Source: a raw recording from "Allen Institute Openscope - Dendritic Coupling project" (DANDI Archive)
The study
Awake head-fixed mice, free to run on a wheel, watch Gabor-patch sequences and natural movies whose patterns are violated in later sessions. A dual-beam two-photon mesoscope records two depths of a visual area at once, to study coupling between apical dendrites and cell bodies.

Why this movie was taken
One of many recordings in the collection, not chosen for what it shows. Female mouse 647715 (Rbp4-Cre;Camk2a-tTA;Ai93, 140 days old), posteromedial visual area; GCaMP6f in layer 5 pyramidal neurons, brighter when calcium rises. Left panel: nominal depth 18 µm, aimed at apical dendrites. Right: 346 µm, aimed at cell bodies. A bright cell can ghost at the same spot in the other panel. Movies play forward, the habitual direction: 'worms' 0.7-9.7 s and 10.7-19.7 s, 'Touch of Evil' 20.7-29.7 s, 'worms' 30.7-39.6 s, with 1 s blanks between. Mean running speed is 0 cm/s in every 2 s bin. The clip is a 39.56 s excerpt (135 frames); planes acquired at 6.8 Hz, two raw frames averaged per frame, then a 3-frame running mean and smoothing (stronger on the right), so brief events are blurred. Motion-corrected by the authors. Contrast is fixed but set separately per panel. Scale not recorded.

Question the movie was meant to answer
What activity appears in each plane during familiar natural movies, and does it relate between planes or to movie timing?

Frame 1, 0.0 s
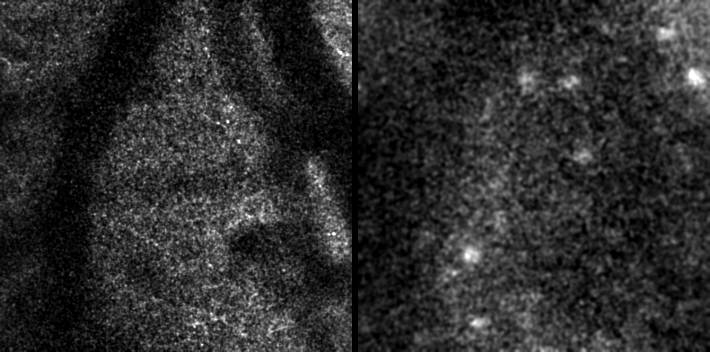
Layer 5 pyramidal neurons span the cortex, with cell bodies in the deep plane and apical dendrites that climb to layer 1 and branch into tufts. In other work, basal dendrites mostly receive local and feedforward input, while tufts receive much of the feedback from higher areas. Spikes that propagate back up the trunk, or calcium spikes started in the dendrite, can couple the two compartments. GCaMP6f reports the calcium that enters with this activity. The experiment asks whether familiar movies drive the tufts and somata together, and whether any response follows movie timing.

The mouse is stationary and the first 'worms' clip has not started, so this frame samples activity before the movie. In the shallow plane, labelled processes form a fine, speckled neuropil with a few bright points and short segments, probably dendrites. Pial vessels cross it as wide dark bands because they lack the indicator and absorb light. In the deep plane, roughly seven or eight compact spots, probably somata, stand above a dim background, the strongest near one edge. Activity therefore looks sparse, but one frame cannot separate a calcium transient from high resting fluorescence, and no dendrite can yet be assigned to a soma.

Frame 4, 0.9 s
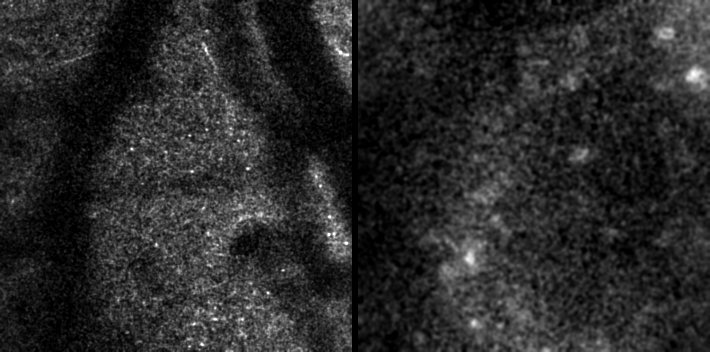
Layer 5 neurons are probably already active as the recording opens, in both planes and without visual drive. In layer 1, a thin process beside the central vessel and another across the large vessel stand out together from 0.3 s. The one by the vessel reaches about 2.5 times its resting brightness near 0.6 s. The dark vessel profile lower in the plane does not change beyond noise, and the surrounding texture stays in register, so calcium entering two dendritic branches is likelier than refocusing. They may belong to one tuft or to two coactive cells.

In the deep plane, two neighbouring somata that were bright at 0.0–0.3 s are fading by 0.9 s, while the soma below them and the bright one near the edge stay visible. GCaMP6f can decay on this timescale, so these two cells are probably ending a transient that began before the clip. The processes begin to brighten, and the somata peak, before 'worms' onset at 0.7 s, so neither can be a response to it. Their overlap in time leaves coupling possible, but no trunk links them.

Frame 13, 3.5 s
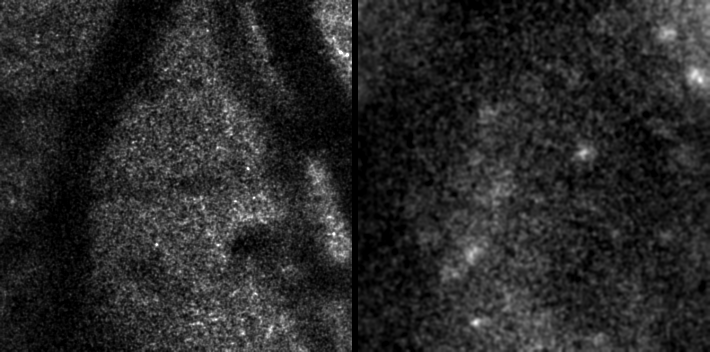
The layer 5 population falls quiet, with no clear response to the first seconds of 'worms' in either plane. In layer 1, the two thin processes are gone by 1.2 s, as expected when calcium clears from thin dendrites, which recover faster than cell bodies in other layer 5 imaging (PMC6974354). The vessel profile and the surrounding texture stay constant, so refocusing is not needed to explain their loss.

The neighbouring pair of deep somata finishes fading by about 1.2 s, which supports a transient ending. The lower-left soma, brightest at the very start, settles to a level it then holds, and the central soma's small dip near 1.8 s and recovery stay within its noise. A cell beside the lower-left soma brightens modestly from 2.7 to 3.2 s, a possible small transient with no matching dendrite. The bright soma near the edge stays strong. Resting fluorescence therefore probably accounts for most of the spots still visible, and nothing here links dendrites to somata.

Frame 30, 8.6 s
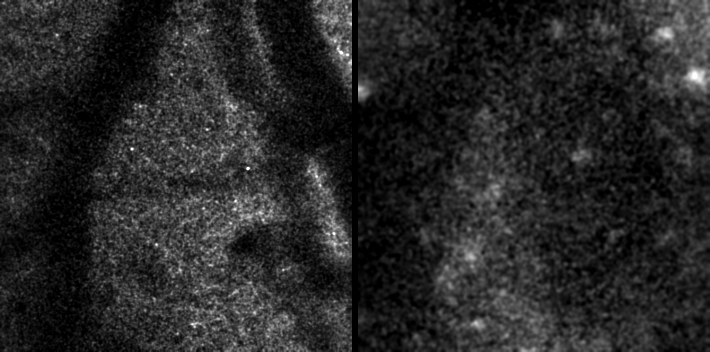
Layer 5 tuft branches now fire a clear, brief calcium event. At 4.4 s a branched dendrite beside the dark vessel profile lights up along its length, together with separate short segments nearby. They peak near 4.7 s at two to two and a half times their resting brightness, and all have faded by 5.3 s. The vessel keeps its shape, so this is probably calcium entry, through a dendritic spike or backpropagating action potentials. Segments lighting together could belong to one tuft or to several coactive cells.

Two deep structures brighten with them: a diffuse patch low in the plane, which declines through 5.9 s, and a small soma near the left side of the field, which fades by about 5.6 s. Both lie away from the bright dendrite, so simple ghosting is unlikely. They are candidates for coupling, but one coincidence, with no traced trunk, cannot establish it.

A soma in the middle of the deep column then rises by 7.1 s, peaks near 7.7 s and falls by 8.6 s, with only a faint thin process in layer 1. From 8.3 s another cell glows at the deep field's left edge. These staggered events during 'worms' suggest sparse firing; the repeat can test stimulus locking.

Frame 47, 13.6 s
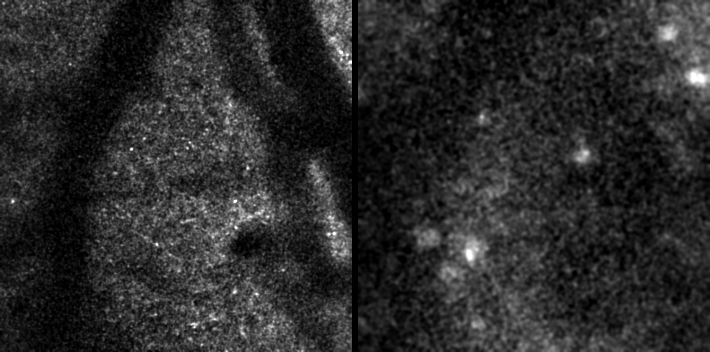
Several layer 5 cell bodies become active almost together about 3 s into the second 'worms' presentation. The left-edge cell is gone by 9.4 s, before the blank, and nothing clear follows the blank or the 10.7 s onset. The weakening of several somata at 11.2 s is not physiological: the deep image slips sideways by about a cell's width for one averaged frame, while layer 1 stays in register.

The upper of the two edge somata brightens to about twice its usual level near 12.1 s, and a small soma near the lower border brightens at 12.4–12.7 s. By 13.3 s the mid-field soma strengthens and a cell beside the lower-left soma brightens. By 13.6 s a rounded neighbour to the left is several times above rest, the lower-left soma is rising sharply, and a small spot appears farther up.

The layer 1 vessel profile and texture do not change, and the deep plane is well registered then, so shared input making nearby neurons fire is likelier than refocusing. No long tuft branch lights up with them. The repeat has not yet reached the earlier tuft event's point, near 14.4 s.

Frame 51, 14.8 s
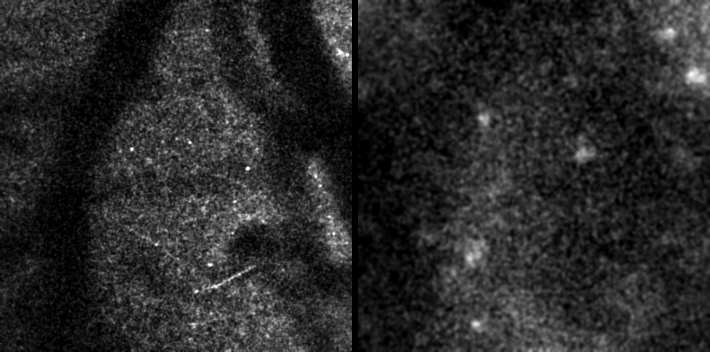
The group of layer 5 somata reaches its peak and clears calcium, and a tuft branch then starts its own event. The lower-left soma peaks near 13.9 s at about two and a half times rest, while its left neighbour fades through 14.5 s. At the same moment a short dendritic segment beside the large vessel, and a bright punctum on that vessel's far side, light up in layer 1. Neither lies over the active somata, so simple ghosting is unlikely. This is a candidate for coupling, although shared input to separate cells would look the same.

At 14.8 s a long, straight dendritic segment stands out beneath the dark vessel profile, where none was visible at 14.5 s, and it is probably entering a calcium event. It appears about 4.1 s after 'worms' onset, against 3.7 s for the first tuft event. That suggests similar timing, but it is a different branch, and two presentations could match by chance.

The small upper soma, bright from 13.9 s, persists through the interval. It precedes the straight dendrite by almost a second, so the two show no clear coupling.

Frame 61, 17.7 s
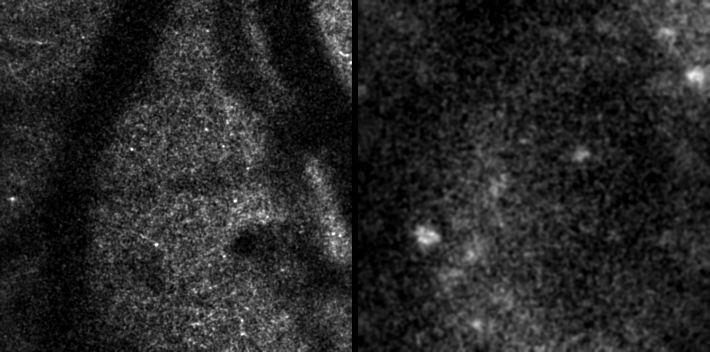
Layer 5 tuft branches fire in two quick steps. The straight dendrite peaks near 15.1 s at about two and a half times rest and is gone by 15.6 s, just as a second set of short segments peaks: several near its former position, one farther up the field and one across the large vessel. These have faded by 16.2 s. The half-second offset suggests different branches or cells rather than one tuft firing as a unit. Both 'worms' presentations have now shown tuft activity about 4–5 s after onset, but two trials cannot prove stimulus locking.

No deep soma rises clearly with these branches; the small upper one fades by 15.6 s. The mid-column soma that was active at 7.7 s brightens again, more weakly, at 16.8–17.1 s.

Between 17.4 and 17.7 s the soma on the left that was active at 13.6 s brightens sharply, to about five times rest, probably from a spike burst. With it, the layer 1 punctum beyond the large vessel, which also lit at 13.9 s, flashes again, and a short segment brightens farther up. The repeat makes coupling more plausible. A faint patch directly over the soma is probably its ghost.

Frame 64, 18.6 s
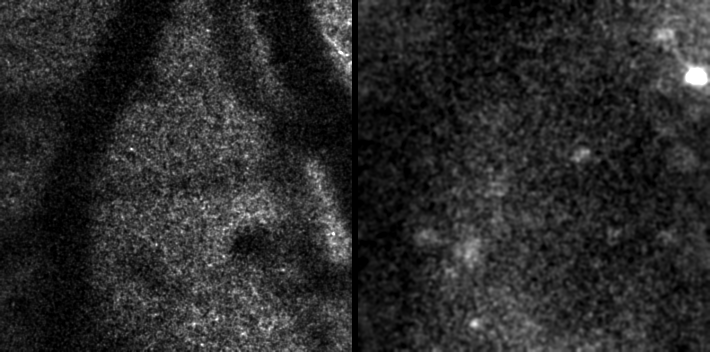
A layer 5 neuron at the deep field's edge probably fires a strong burst: its soma, steady through 18.0 s, brightens sharply by 18.3 s and is clipped at the display maximum through 18.6 s, so its true peak is hidden. A thin process, probably a proximal dendrite, stands out from it toward the soma above, which barely changes. The left soma that fired at 17.7 s holds to 18.0 s, then nearly vanishes by 18.6 s, consistent with a calcium transient ending. The bright layer 1 punctum that flashed with it fades somewhat sooner, as thin processes often do.

In layer 1, thin processes near the edge cell's corner brighten by 18.6 s, which is a candidate for coupling. They lie across from the vessel-dark spot over the soma, so simple ghosting is unlikely. The vessel profile and the rest of the layer 1 texture stay unchanged, so refocusing is not needed to explain the edge cell's rise or the left soma's fall. The two somata fire in sequence rather than together.

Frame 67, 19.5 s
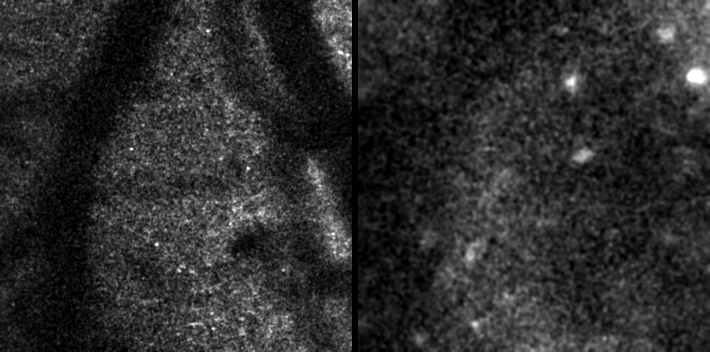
The layer 5 neuron at the deep field's edge is probably clearing calcium after its burst, while a second soma begins its own event. The edge cell stays clipped at the display maximum, but its saturated area halves from 18.9 to 19.5 s and the thin process leading from it fades by 19.2 s, as expected when spiking slows or stops.

Well to its left, a barely visible soma emerges at 18.9 s and is bright by 19.2 s, with short extensions that may be proximal dendrites. It lies where one of the two neighbouring cells was fading in the opening second, so this neuron has probably now been active twice; its partner does not join it. No matching spot appears in layer 1, which argues against ghosting.

The corner processes in layer 1 weaken while the edge cell is still bright, which fits the faster calcium clearance of thin dendrites but does not prove coupling. Both somatic changes occur late in 'worms', before its 19.7 s end, so neither is an offset response.

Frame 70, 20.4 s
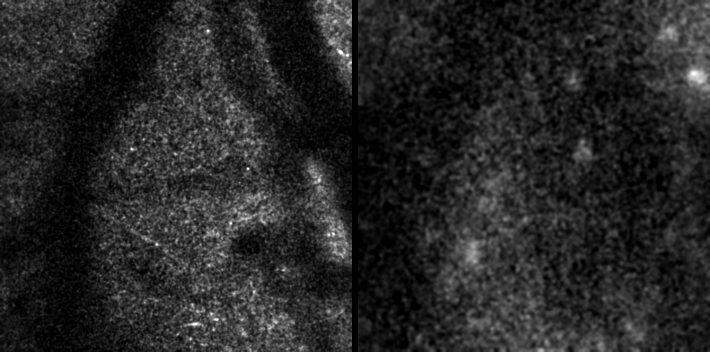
Two layer 5 neurons are clearing calcium after their bursts. The soma that lit up at 19.2 s dims steadily from 19.8 s and is nearly lost by 20.4 s, within GCaMP6f decay plus the blur from averaging. The edge cell also falls, its clipped area shrinking until two bright lobes show. These may be two adjacent cells or an uneven section through one soma.

The mid-field soma weakens by 20.4 s and changes outline, but the deep image begins to slip sideways around then, so its shape cannot be trusted in that frame. In layer 1, where the vessel profile keeps its form and the texture stays in register, a short bright segment low in the field stands out from 19.8 s and peaks near 20.1 s. This is probably a brief local dendritic event; no deep soma rises with it. The faint oblique process near the large vessel varies little beyond its noise, so its clearer look at 20.4 s need not mean activity. The decline straddles 'worms' offset at 19.7 s, but the edge cell was already falling before it, so no offset response is shown.

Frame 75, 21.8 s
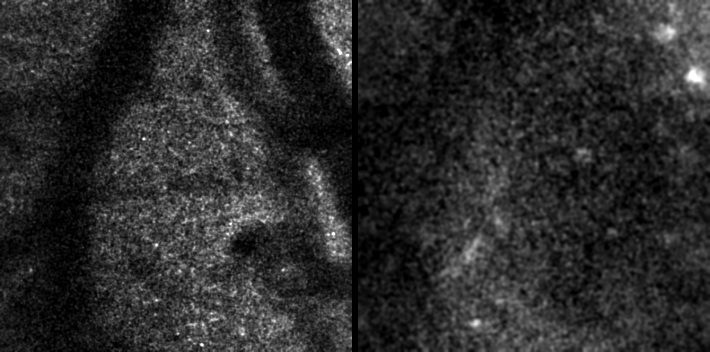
The opening of 'Touch of Evil' at 20.7 s brings no clear population response in layer 5. The somata that look weak at 20.4–21.0 s are blurred by a sideways slip of the deep image, by about a cell's width, not silenced; they are back in register by 21.3 s. Layer 1 does not move at the same time, and its vessel profile is unchanged, so this is probably a fault in aligning the deep plane rather than a depth shift of the brain.

After the slip, the lower-left soma remains diffuse and a narrow oblique streak crosses its position by 21.6 s, sharper at 21.8 s. This is probably a dendrite or a slightly different slice through neighbouring cells, since calcium alone would not reshape a soma. The small lower-border spot returns to its usual brightness by 21.8 s. The edge cell and its upper neighbour strengthen modestly from 21.3 s. No tuft event accompanies these changes, so coupling remains unshown.

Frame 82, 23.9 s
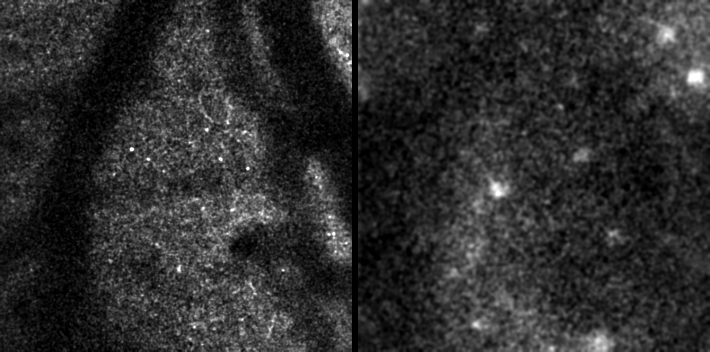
Layer 5 dendrites and several cell bodies become active almost together, a strong candidate for coupling. First, the upper edge soma brightens to nearly twice its usual level at 22.1–22.7 s, with a modest rise in the edge cell, and falls back. In layer 1, a short curved branch below the vessel profile then about doubles in brightness by 23.6 s, with thin segments near the central vessel. A loop-like process and bright puncta, possibly branches cut in cross-section, join them. The vessel profile stays constant, so calcium entry is likelier than refocusing.

In the deep plane, the mid-column soma, active earlier at 7.7 and 17 s, emerges at 23.6 s and brightens further by 23.9 s to several times rest, while the mid-field soma stays steady. A smaller spot to its right and a patch at the deep field's lower border rise alongside it. Layer 1 has no bright spot matching the main soma, which argues against ghosting.

The slight dendritic lead cannot be trusted, because the deep image slips sideways at 23.6 s, and shared input to different neurons could also explain the coincidence. The event begins about 2.6 s into 'Touch of Evil', so tuft events are not confined to 'worms'.

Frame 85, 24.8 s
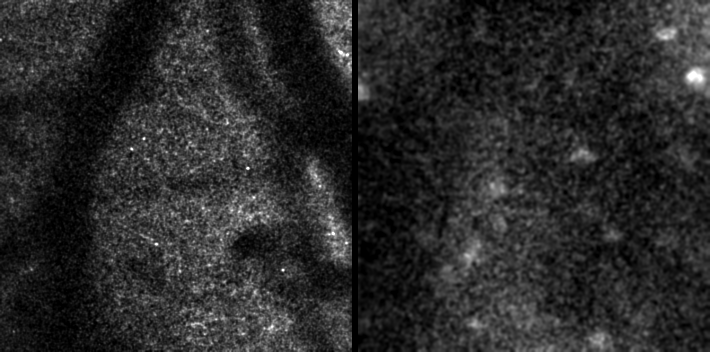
The layer 5 neurons that fired in the mixed event are clearing calcium, after the layer 1 dendrites had already begun to fade. The loop-like process is dim by 24.2 s, while the main soma is still bright. The soma then falls steadily, to a weak spot by 24.8 s. In other layer 5 recordings, dendritic calcium signals rise and decay faster than somatic ones (PMC6974354), so this order is compatible with coupling, but also with separate cells sharing input.

The layer 1 vessel profile and texture do not change, and the deep plane is back in register, so the fall is probably genuine clearance rather than loss of focus. Many layer 1 puncta and the curved branch vanish by 24.5 s, as expected if they were bright only briefly and then left the averaging window.

The lower-border patch peaks slightly later than the main soma, stays bright to 24.5 s, then dims. A cell at the deep field's left edge, which also fired near 8.3 s, emerges by 24.2 s. The somata therefore do not rise or fall in unison.

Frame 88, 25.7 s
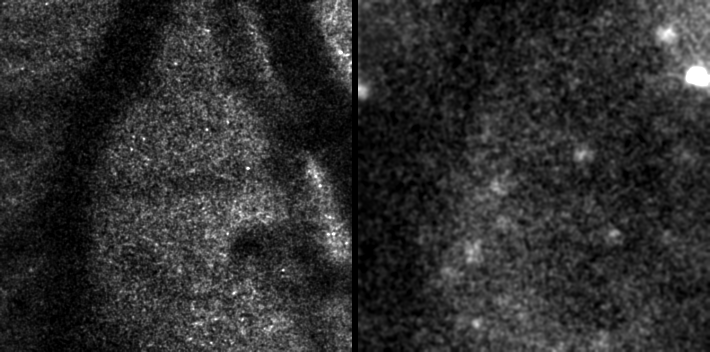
Two layer 5 neurons at opposite edges of the deep field probably burst in overlapping time. The bright edge cell brightens by 25.1 s, and its clipped area keeps growing through 25.7 s, so spiking may be continuing, although clipping hides the true peak. By 25.4 s thin processes, probably proximal dendrites, stand out between it and the soma above, as in its burst at 18.3 s. The left-edge cell peaks at 25.4 s at about six times rest, its second event after the one near 8.3 s. A small spot to the right of the field also brightens again at 25.4 s.

Layer 1 stays in register and its vessel profile does not change, so refocusing does not explain these rises. The layer 1 corner processes strengthen only slightly, a weak repeat of the earlier coupling candidate, and no broad tuft event occurs. The lower-border patch fades.

The edge cell's burst starts about 4.4 s into 'Touch of Evil', against 7.6 s into 'worms', and the left-edge cell likewise peaks earlier in this clip. They share no fixed delay from clip onset.

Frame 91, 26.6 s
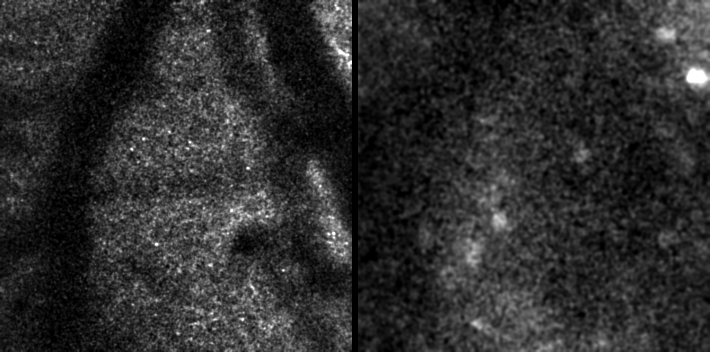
The bright layer 5 neuron at the deep field's edge is probably past the peak of its second burst and clearing calcium. Its clipped area holds to 26.0 s, then shrinks through 26.6 s, and the fine processes around it fade, as after its first burst. The left-edge cell falls over the same half second and is lost by 26.3 s, and the small spot to the right dims too. Both had just peaked, so this is probably calcium clearance; the vessel profile and texture give no sign of refocusing.

Between the lower-left soma and the mid-column one, a compact soma emerges at 26.3 s and is several times above rest by 26.6 s, probably a transient. No matching layer 1 spot suggests ghosting. The short branch below the layer 1 vessel that fired at 23.6 s brightens again with it, more weakly, while the vessel stays constant, so dendritic calcium entry is plausible. That branch fired earlier without this soma, and no trunk is traced, so this remains only a weak coupling candidate.

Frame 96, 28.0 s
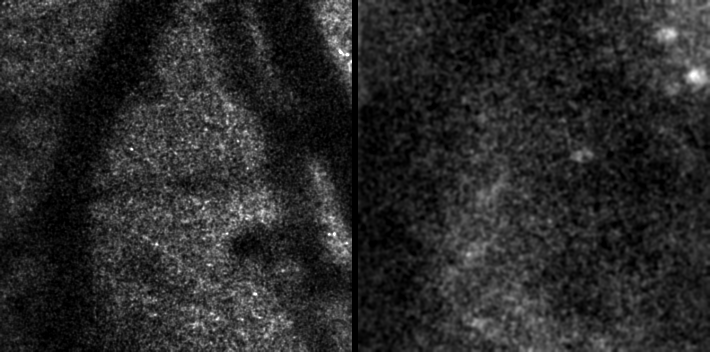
Two layer 5 cell bodies clear calcium late in 'Touch of Evil', with no broad tuft event in this interval. The compact soma that emerged at 26.3 s peaks near 26.9 s, falls by 27.2 s and is lost by 27.8 s. This rise and fall supports the earlier reading of a transient. The short layer 1 branch that brightened with it fades by 27.2 s. Their similar timing keeps coupling possible, but no connection is traced.

The edge cell continues its decline, its clipped area shrinking to a small core by 28.0 s, consistent with slow clearance after a strong burst. The deep image slips sideways by about a cell's width at 27.8 s, which blurs the frames on either side. That probably accounts for the lower-left soma turning diffuse and the mid-field soma dimming and then returning, since layer 1 stays in register.

In layer 1, a small bright spot, probably a dendrite segment, stands out near the central vessel at 27.2–27.5 s, then weakens. No soma rises with it, so it may be local dendritic activity.

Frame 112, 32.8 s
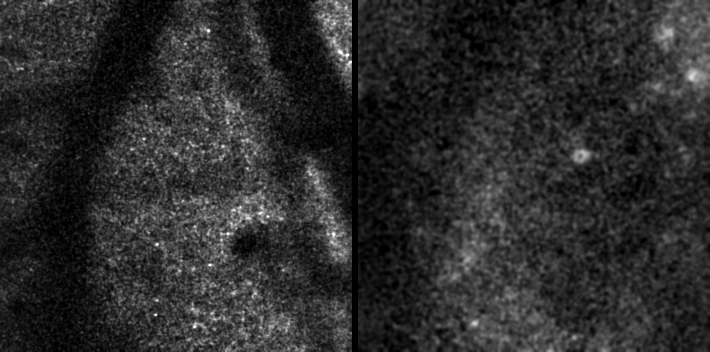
Layer 5 tuft branches probably fire another calcium event late in 'Touch of Evil'. From 28.6 s puncta and short segments brighten together below the layer 1 vessel profile, with peaks near 28.6 and 29.2 s, and fade by about 29.8 s. They include the branch that fired at 23.6 and 26.6 s, which again about doubles in brightness. The vessel keeps its shape, favouring calcium entry. The event starts before the 29.7 s offset, so it is not an offset response, and no deep soma rises clearly during it.

The upper edge soma brightens to almost twice its usual level at 29.8–30.1 s, as the branches finish, and is falling by 30.7 s. It begins at about movie offset, but this cell did not rise after the two 'worms' offsets, so an offset response is not shown. The edge cell itself changes little.

No clear response follows 'worms' onset at 30.7 s. The deep image slips sideways at 32.5 s, which dims several somata. By 32.8 s the mid-field soma becomes a bright ring, probably cytoplasmic GCaMP around its nucleus, in a modest transient. The layer 1 vessel does not change clearly with it.

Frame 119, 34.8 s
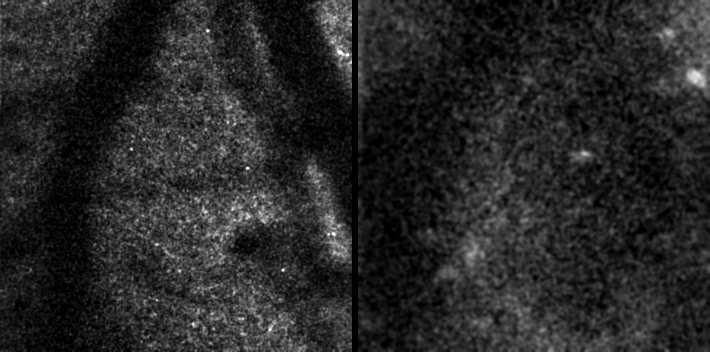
The layer 5 population stays quiet about 2–4 s into the third 'worms' presentation. The mid-field soma holds its ring through 33.1 s, then loses it and dims by 33.4 s. The layer 1 vessel profile does not change beyond noise, so this is probably a modest transient ending. The deep image slips sideways partly around 33.4 s and again at 34.2 s, which also softens the somata. The edge cell is dimmer than in the earlier clips. The lower-left soma looks like a faint ring at 34.2–34.5 s, but the slip falls at that moment, so it should not be read as a burst.

No branch in layer 1 lights up along its length; only isolated puncta appear. The first tuft event began 3.7 s after 'worms' onset, equivalent to 34.4 s here, so its absence weakens stimulus locking. The second began at 4.1 s, equivalent to 34.8 s, so a later event could still match it.

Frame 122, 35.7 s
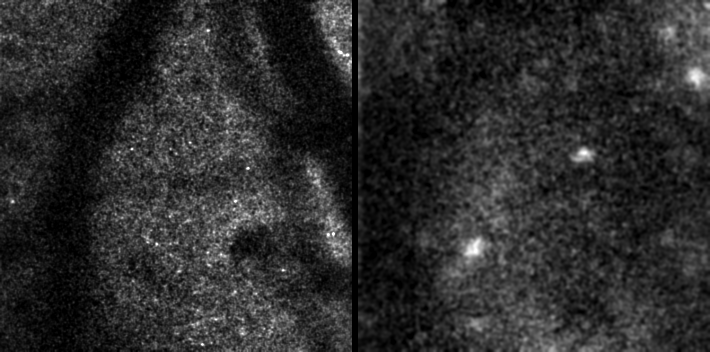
Two layer 5 neurons become active in the deep plane without a matching tuft event. The mid-field soma leads, reaching nearly twice its usual brightness by 35.4 s. The lower-left soma stays diffuse and faint through 35.4 s, then becomes compact and bright by 35.7 s, probably as it fires a burst. A brief sideways slip of the deep image at 35.1 s contributes to the earlier diffuseness, but it is over before either cell reaches full brightness. The edge cell holds roughly steady and the layer 1 vessel profile does not change beyond noise, so calcium entry is the likelier cause of both rises. Layer 1 has no bright spot at the lower-left soma's position, which argues against ghosting.

In layer 1, only scattered puncta change. The interval now covers 4.1–5.0 s after 'worms' onset, when tuft branches were active in the second presentation, so their absence further weakens stimulus locking. The lower-left soma also rises later than in that presentation, where it brightened at about 2.9 s.

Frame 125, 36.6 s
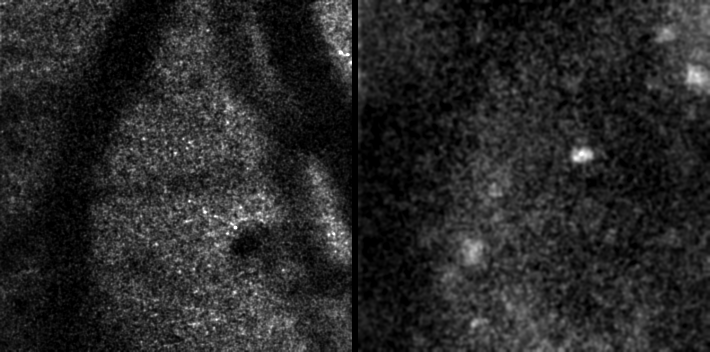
Two layer 5 somata peak close together, and layer 1 gives a small matching signal. The lower-left soma peaks near 36.0 s at about three and a half times rest, stays bright through 36.3 s, then drops sharply to a diffuse patch by 36.6 s as calcium clears. The mid-field soma peaks slightly later, at 36.3–36.6 s, more than twice its usual level. The layer 1 vessel profile does not change beyond noise and both planes are in register, so these are probably genuine bursts.

As the lower-left soma peaks, the bright layer 1 punctum beyond the large vessel flashes again, with a small spot nearer the soma. The punctum also flashed at 13.9 s, at this soma's earlier peak, but at 17.7 s it accompanied the soma to the left instead. One parent cell cannot explain all three, so shared input or overlapping branches remain likely; coupling is suggested, not shown.

Short segments and puncta beside the vessel profile stand out by 36.3 s and persist. At about 5.6 s after 'worms' onset, they are later than the tuft onsets in the first two presentations and give little support for stimulus locking.

